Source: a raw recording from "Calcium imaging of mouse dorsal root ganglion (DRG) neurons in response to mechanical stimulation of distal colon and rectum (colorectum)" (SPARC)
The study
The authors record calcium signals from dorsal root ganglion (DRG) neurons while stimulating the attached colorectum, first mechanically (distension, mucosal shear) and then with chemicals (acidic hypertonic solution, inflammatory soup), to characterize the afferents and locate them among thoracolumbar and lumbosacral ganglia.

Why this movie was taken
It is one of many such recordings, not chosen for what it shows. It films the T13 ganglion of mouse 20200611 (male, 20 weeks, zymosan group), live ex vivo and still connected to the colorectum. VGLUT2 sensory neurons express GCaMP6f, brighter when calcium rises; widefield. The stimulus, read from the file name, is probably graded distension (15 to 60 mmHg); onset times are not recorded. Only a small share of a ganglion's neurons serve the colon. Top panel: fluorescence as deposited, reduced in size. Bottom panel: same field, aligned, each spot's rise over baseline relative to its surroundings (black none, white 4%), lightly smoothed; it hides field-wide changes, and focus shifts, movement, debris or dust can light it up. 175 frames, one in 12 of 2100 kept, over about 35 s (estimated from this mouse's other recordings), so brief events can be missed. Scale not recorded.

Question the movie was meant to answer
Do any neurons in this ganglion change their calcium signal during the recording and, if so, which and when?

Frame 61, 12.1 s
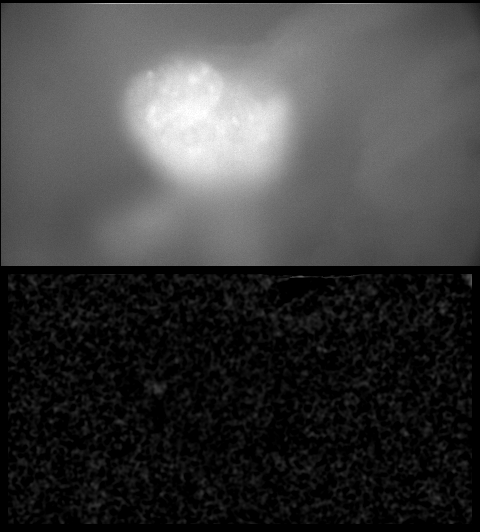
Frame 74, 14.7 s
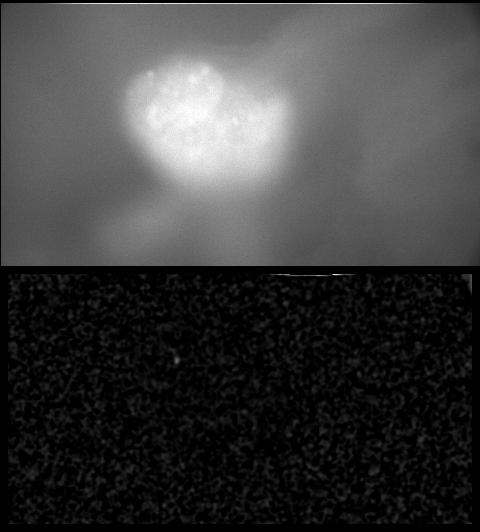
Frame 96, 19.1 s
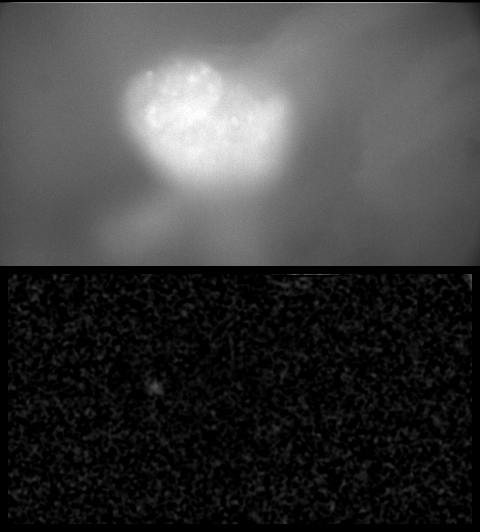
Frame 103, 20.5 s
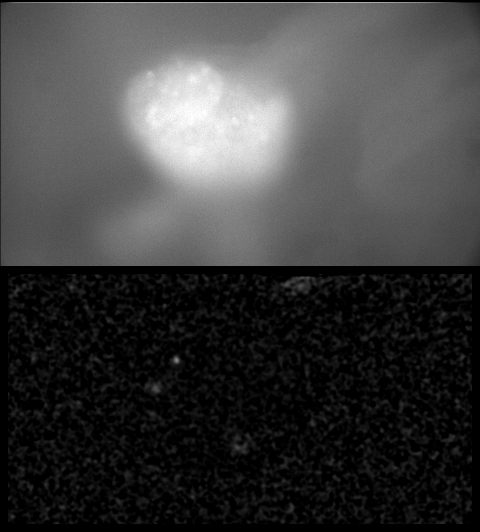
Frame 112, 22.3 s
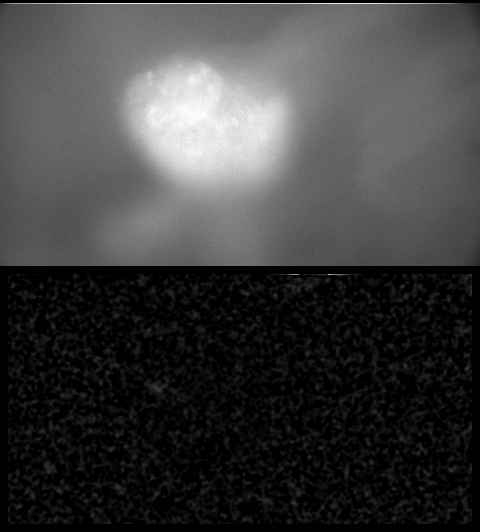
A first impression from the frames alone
One lone neuron switches on repeatedly, then stays on. Seen: the spot stays near baseline for about 12 s. It then rises in one fixed, soma-sized place to just under 2% (13.6 s), 2.5% (20.2 s), 1.6% (26.6 s), and from 27.6 s to about 3%, which it holds with dips to the end. Its neighbours do not follow, and the fall at 21.3-22.3 s occurs while the lobe is sharp. Known: GCaMP6f in a DRG soma rises with spike-driven calcium entry and clears over one to a few seconds. Inference: this is intermittent firing that becomes sustained. It is probably spontaneous, because the notes report similar flicker in this ganglion's shear-flow recordings. A change in depth of this one cell is not excluded.

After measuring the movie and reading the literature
One sensory neuron fires on and off
In a mouse sensory ganglion still wired to the bowel, one nerve cell brightens and dims two or three times and is bright at the end; the signal is real, but this film cannot settle whether the cell fires by itself or because the bowel was stretched.

What cannot be settled comes first: there is no nerve block, valve record, reference dye or full-rate film here, and the one test of stimulus timing was non-significant. The cause of this cell's activity is untested.

What is seen is solid. One sharp, soma-sized spot is quiet to about 12 s, then peaks at 2-2.5% near 13-15 s, about 3% at 20 s, about 1.8% at 26.6 s, and stays near 3% for the last seven seconds. Counted by threshold this is two or three events, not cleanly four. No random position of 300 varies as much, and static bright features vary less than a third as much. The spot is in the deposited fluorescence, and the trace without any alignment or time smoothing matches the aligned one (r=0.98), so alignment and the processed panel did not create it. Keeping one frame in 12 can hide or merge brief transients, and the reduced image size blurs neighbours together. The fall near 22 s occurs at constant focus and position. The slower climb correlates with motion and time when not detrended, so some contribution there is possible.

Step times can be inferred from tissue movement, using a sister film that moves on at about 5, 12, 18.4 and 25 s and off about 5 s later, in line with the published four 5-s steps. This movie moves at the same onsets. Against them the evidence is split. The mean climbs 0.01, 1.49, 1.63, 2.08% across steps, as in a high-threshold afferent. Yet only one of four onsets is followed promptly by a clear rise and none of four offsets by a clear fall; the signal outlasts the last step. Shifted timings do as well (p=0.18-0.24), but the test found no responder among 12 other spots either, so it is weak.

In the same-plane shear recording a sharp source at the matching place is active in the first second, before movement marks flow: 2.03%, none of 400 random positions above 0.55%. The other shear film shows no such early activity. Ongoing firing is narrowly favoured (50%) over distension-driven firing (40%). The first reader's 'probably spontaneous' was too firm.

The nearest paper opened, PMC11017743, already images spontaneously active DRG neurons in inflamed mice and proves their origin by block. What remains is one further, unexplained example. One cell in one mouse says nothing about zymosan.

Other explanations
1. Distension-evoked or distension-modulated firing of a high-threshold afferent, about 40%. For: silent in step 1 (0.01%), then 1.49, 1.63 and 2.08% in steps 2-4, the order expected of the authors' HT-muscular class; first rise within about 0.3 s of step 2. Against: 1 of 4 onsets and 0 of 4 offsets followed, rise about 1 s late at step 3, largest rise 2.6 s into step 4, activity before shear, non-significant alignment. A slow climb with time would give the same step order. The alignment test has about 33 shifts and little power.

2. Focus or depth change of this one cell, about 5%. Against: 20 s event with constant lobe sharpness and position, static neighbours flat. For: undetrended correlation with motion and sharpness; no calcium-insensitive channel.

3. Dust or alignment artefact, about 2%. A faint dust arc lies nearby, but dust steps at 5-8 s and stays flat, and the unaligned trace matches the aligned one (r=0.98).

4. Non-neuronal signal, about 1-2%; unlikely given VGLUT2-driven expression (established knowledge), not tested.

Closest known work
Nearest: PMC11017743 (opened). In vivo GCaMP6s in mouse L4 DRG shows spontaneously active neurons in inflammatory pain, silenced by lidocaine. Same: calcium activity without a stimulus in single DRG somata. Differs: limb, in vivo, minutes-long recordings, a nerve block proving peripheral origin. Left as new here: only one further example, in a T13 ganglion ex vivo, with cause unproved.

PMC6513768 (opened): graded 5-s distension, 27 s recordings, GCaMP6f in intact lumbosacral DRG; HT-muscular cells respond only at 30 mmHg and above. Same preparation type and a possible class for this cell. Differs: L5-S1; ongoing activity not described in passages read.

PMC7991386 (opened): same group and method, including T13; passages read describe evoked responses only.

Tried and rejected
Treating Lyr1_2 and Lyr2_2 as the same moments in two focal planes, as the paper's method suggests: movement peaks differ (6.0 s against 8.2 s), bright Lyr1_2 cells leave no blurred trace in Lyr2_2 (correlations -0.41 to 0.27), and the 30 s dimming is only in Lyr2_2. They look like separate trials, which is not proved; Lyr1_2 therefore gave no depth control. The shear pair also disagrees at this site (r=-0.17): Lyr1_3_S shows no early activity (-0.55%), so the pre-flow activity rests on 1 of 2 shear movies.

The step test on 12 other active spots (7 positions in Lyr1_2, 5 in L1) gave p=0.06-0.71, none below 0.05, so that test did not detect any clear responder and its failure here is weak evidence.

A displacement estimate from the black border had quantisation jumps; corrected by continuity, still imperfect. A faster clock (27 s in total) was dropped: the sister film shows about 5 s on and 1.6 s off. Single-spike fitting was not attempted at one frame in 12. First script failed on a library option.

